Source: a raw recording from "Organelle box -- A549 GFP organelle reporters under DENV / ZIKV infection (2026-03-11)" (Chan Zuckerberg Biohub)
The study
Live A549 human lung adenocarcinoma cells, each well carrying one GFP-tagged organelle marker, were imaged in 3D every 6 h on a spinning-disk confocal in two uninfected wells and in wells given Dengue or Zika virus. The collection allows organelle and cell appearance to be compared between conditions; this field was not chosen for what it shows and may be uneventful.

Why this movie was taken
It is one of 17 uninfected control fields with this marker (wells A2 and B2); this one is from well A2. Left: GFP-tagged LAMP1, a lysosome marker, as a maximum projection that may not span the whole cell depth, reduced in size, shown with gamma 0.7; the brightest parts can saturate. Right: label-free phase of the same field, one plane. Both are grey; 0.353 µm per pixel, each panel about 210 µm wide. Only 4 frames, at 0, 6, 12 and 18 h after the first frame, so cells can move, divide or detach unseen between frames. No virus was added here. Contrast is fixed across the set, with no added correction for bleaching, drift or focus. Fields of one well may overlap and are not independent replicates.

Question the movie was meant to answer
Without virus, how do the LAMP1 signal and the cells' number, shape and position compare across the four time points?

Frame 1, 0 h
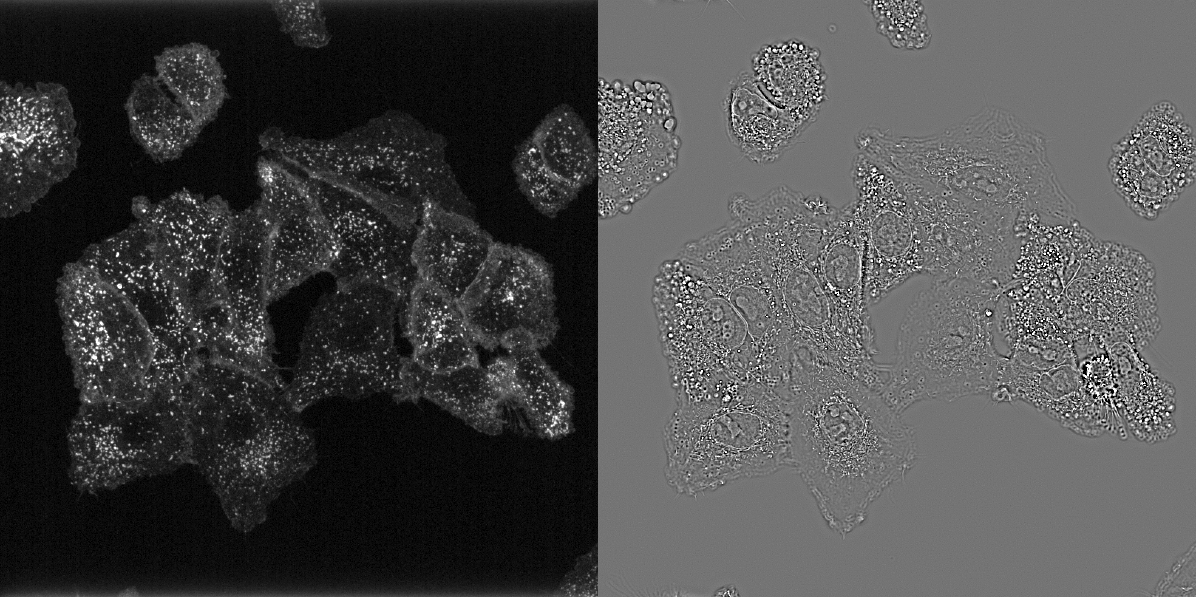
These are A549 cells, an epithelial line from a human lung adenocarcinoma, which grow as adherent islands and keep dividing and crawling when healthy. LAMP1 is a heavily glycosylated protein of the lysosome's limiting membrane. Newly made LAMP1 travels through the Golgi to late endosomes and lysosomes, some of it by way of the plasma membrane, and motors then carry these organelles along microtubules between the cell centre and the periphery. With no virus added, the series probes how much lysosome distribution and cell behaviour vary on their own over 18 h, the baseline for judging Dengue or Zika effects.

At the start, roughly a dozen or more cells form a loose island around a cell-free gap, with single cells and a pair nearby. Every cell carries many separate LAMP1 puncta, most likely lysosomes and late endosomes; some cells gather them beside the nucleus, while others scatter them widely. Fainter LAMP1 along cell borders suggests a surface pool, though overlapping or thicker edges would also look brighter in projection. Brightness differs between neighbours, probably through unequal expression and cell thickness. Most cells are spread with intact nuclei; several are compact and full of refractile granules, perhaps vacuoles or lipid droplets, which phase alone cannot identify.

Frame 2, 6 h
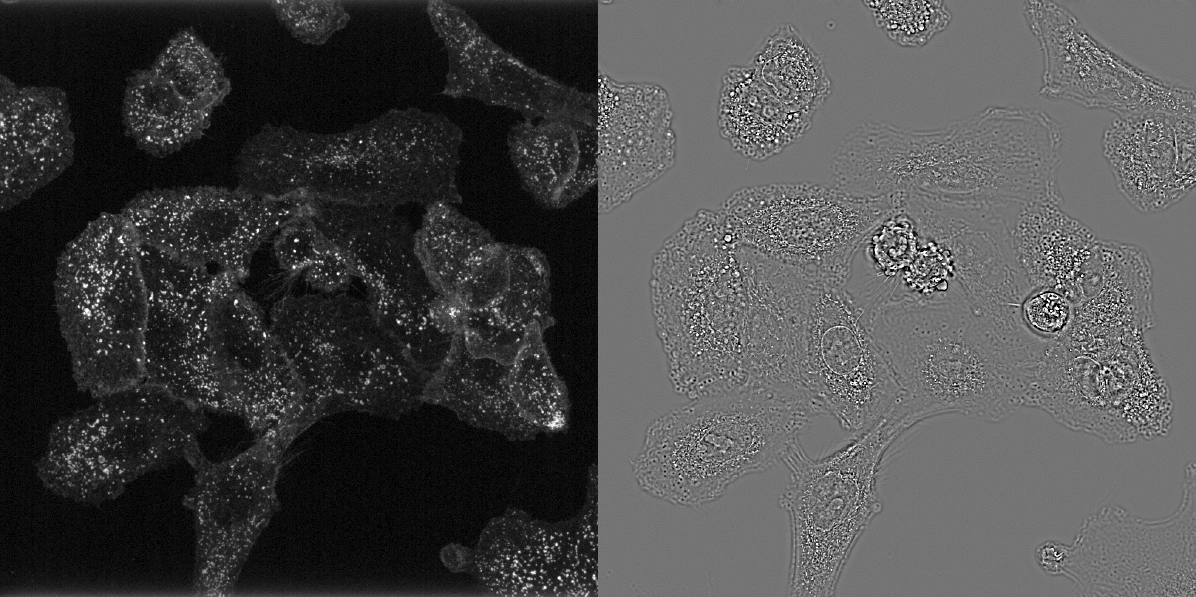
The uninfected island is remodelling by crawling and spreading. The lower cell has stretched into a long, narrow shape that extends away from the group while still tethered to it, and the cells around the central gap have spread into much of it. At the left edge of the field, the cell with a tight LAMP1 cluster now has scattered puncta and a flatter, less granular body. Its lysosomes were probably carried outward along microtubules as it spread, though flattening alone would also separate them. Other cells have entered from the right side.

Two adjacent cells beside the gap are now small, rounded and lumpy, yet they keep plenty of bright LAMP1 puncta, packed at least as densely as in spread cells and partly lined up where the two touch. They could be blebbing daughters of a division or dying cells, and their lysosomes do not decide it. A third rounded cell on the island's right side has a smoother outline and one bright LAMP1 clump; it could be entering division or detaching. Fine LAMP1-positive threads fan out from the cleft between the pair, probably retraction fibres left as cells pulled in. These are too thin to be bright through cell thickness, which strengthens the case for a surface LAMP1 pool.

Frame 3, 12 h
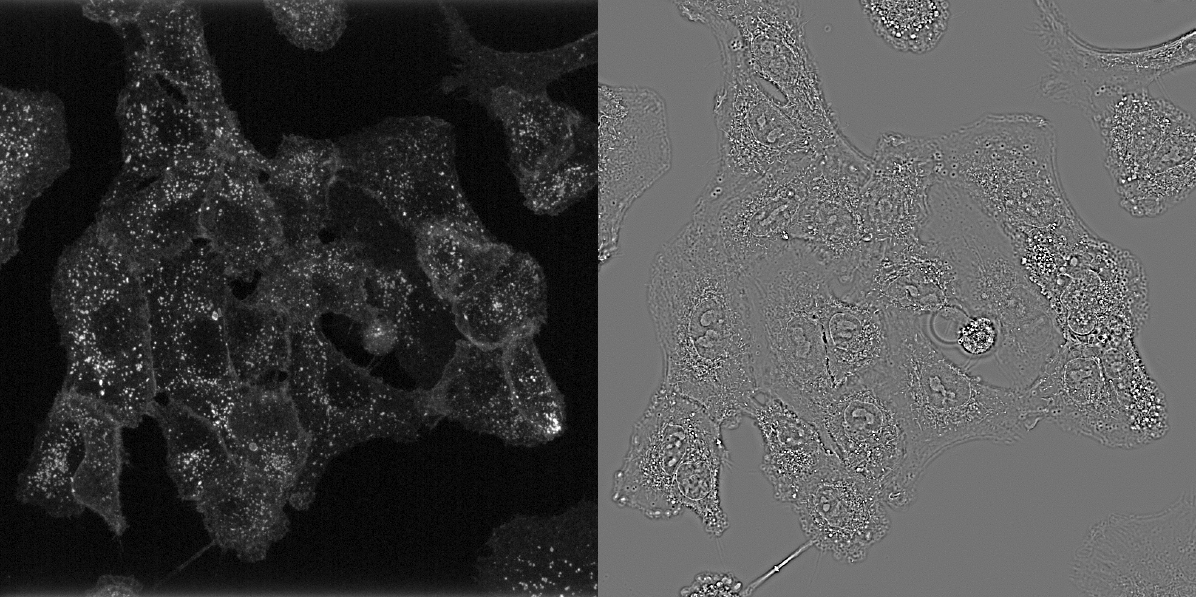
The uninfected island has become more crowded and continuous, consistent with cells joining, crawling and probably dividing. A column of spread cells now links it to where the isolated pair lay, suggesting the pair joined. The single cell at the lower left has been replaced by two adjoining cells with separate nuclei and a LAMP1-lined border. They may be daughters, but no mitosis was caught, and their LAMP1 differs: one is crowded with bright puncta, while the other has about half as many bright ones and more diffuse signal, so an unrelated neighbour could have moved in. The long lower cell is no longer stretched out. A straight, LAMP1-positive strand with a bead near its middle now ties the island to a cell below, a form that fits the intercellular bridge and midbody left by a recent division, though a tether drawn out as two cells parted could look alike.

Spread cells occupy the rounded pair's former site; the pair may have divided and respread, or been lost and replaced by neighbours. Nearby, one rounded, granular cell bears a clear bubble about 11 µm across, suggesting membrane ballooning and possible death. Its bright LAMP1 clump resembles that of the third rounded cell, which lay within 30 µm, but its origin is uncertain.

Lysosomes remain punctate. A few LAMP1 rings fit enlarged lysosomes or late endosomes, marked at their limiting membrane, while one right-hand cell keeps its bright LAMP1 cluster at its outer tip.

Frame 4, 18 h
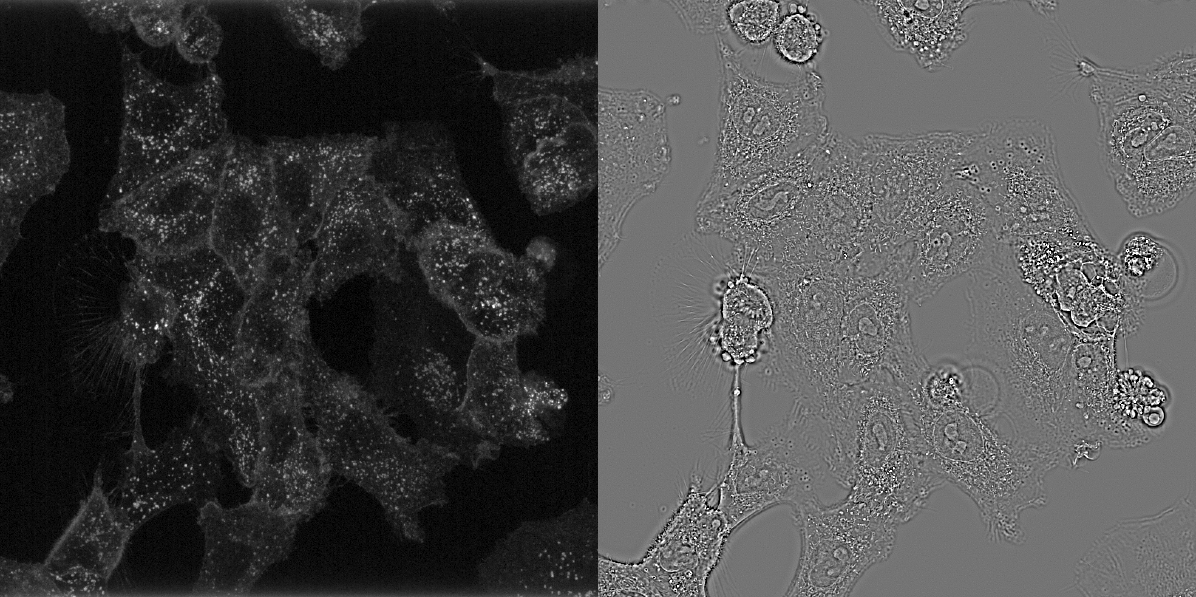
The uninfected island keeps remodelling, and several cells have given up their spread shape. The large cell on its left margin has pulled in to a compact body over a fan of LAMP1-positive retraction fibres, with a thicker, beaded tether to a cell below. The cell is probably dividing: it has a waist between two lobes, with blebs gathered mostly toward the far ends, as in cytokinesis. Its fibres still reach almost to the edge it held 6 h ago; in HeLa cells, fibre tips stay put during mitotic rounding but slip inward when interphase cells detach (PMC10165398). Early death is less likely but not excluded. Its bright puncta persist, so lysosomes remain distinct.

Two equal, rounded cells side by side at the top, each full of puncta and one with a few blebs, look like recent daughters. By contrast, the bubble-bearing cell near the centre has lost about half of its LAMP1 signal, far more than its neighbours, which fits death, though it now lies out of focus and may partly sit outside the projection. On the right margin, another rounded cell has a bubble, and the cell tip with clustered LAMP1 is now heavily blebbed, probably dying. Between them, a right-hand cell or overlapping pair shows two nuclei edged by large clear spaces with no obvious LAMP1 rim, so these are probably not swollen lysosomes.

The central gap has reopened, wider than at the start, as neighbours shifted. Most spread cells keep scattered LAMP1 puncta, so turnover and shape change occur here without added virus.

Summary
LAMP1 marks the limiting membranes of late endosomes and lysosomes, which motors distribute along microtubules as these uninfected epithelial cells spread, crawl and divide. At 0 h, a loose island of A549 cells surrounded a gap, with widely scattered LAMP1 puncta in some cells and clustered puncta in others. By 6 h, cells had stretched and spread, while two rounded, lumpy cells beside the gap, still rich in puncta, trailed LAMP1-positive fibres. At 12 h, the island was more crowded and had a new upper column of cells; a lower-left cell had been replaced by two neighbours, possibly daughters, and a beaded strand like a division bridge tied the island to a cell below. One rounded cell carried a large bubble. By 18 h, the left-margin cell had contracted over a fan of fibres and was probably dividing, two round cells at the top were probably daughters, and the right-hand cell that had held a bright LAMP1 cluster at its tip was blebbed. The gap had reopened, to about twice its starting area. Through all this, most spread cells kept discrete, scattered puncta, so their lysosomes remained separate organelles.

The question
Partly answered. LAMP1 stays punctate in all four frames, with faint border signal, while the degree of clustering varies among cells and over time. Puncta dim steadily, their typical brightness falling by about a third from 0 to 18 h, with about a fifth fewer detected per cell area. Three other uninfected fields, from both wells, dim by roughly a quarter to a third, so the fall is not special to this field; bleaching, cell flattening or falling expression could cause it, and lysosome content cannot be judged. Cell number in view rises, most clearly from 6 to 12 h, from roughly two dozen to about thirty by eye, through probable division plus cells entering or joining. The area covered by cells grows from about 47% to 59% at 12 h, then slips to 55%. Shape changes strongly: spreading and elongation at 6 h, crowding at 12 h, and several rounded or blebbed cells at 18 h. Positions shift too much in 6 h to follow every cell, and only the left-margin cell at 18 h was probably caught in division. One field cannot represent the wells.

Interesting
1. Retraction fibres carry LAMP1 (6 and 18 h). They are too thin to be bright through cell thickness, so LAMP1 probably reaches the plasma membrane, as newly made LAMP1 does in HeLa cells on its way to lysosomes (PMC13193097), perhaps increased by tagged-protein expression. Moderately sure. Staining unpermeabilised cells for LAMP1's lumenal domain, and comparing untagged cells, would test this.

2. Rounded, granular cells carry large clear bubbles (12 and 18 h), and the central one loses about half of its LAMP1 by 18 h. In an uninfected field of the other well, a similar body sits unspread for hours beside fragments, and its bubble has a thin LAMP1 rim. This suggests membrane ballooning during lytic death, possibly after apoptosis. Fairly sure of damage, unsure of the pathway. Imaging every few minutes with a membrane-impermeant DNA dye and a caspase reporter, with and without caspase inhibition, would separate these.

3. Many cells, especially on the island's left side, lose refractile granules between 0 and 12 h, while some right-hand cells keep them. They may be recovering from plating or clearing vacuoles or lipid; flattening or a different focal plane could mimic this. Low confidence. Lipid-droplet and endocytic-tracer labelling with phase z-stacks would identify the granules.

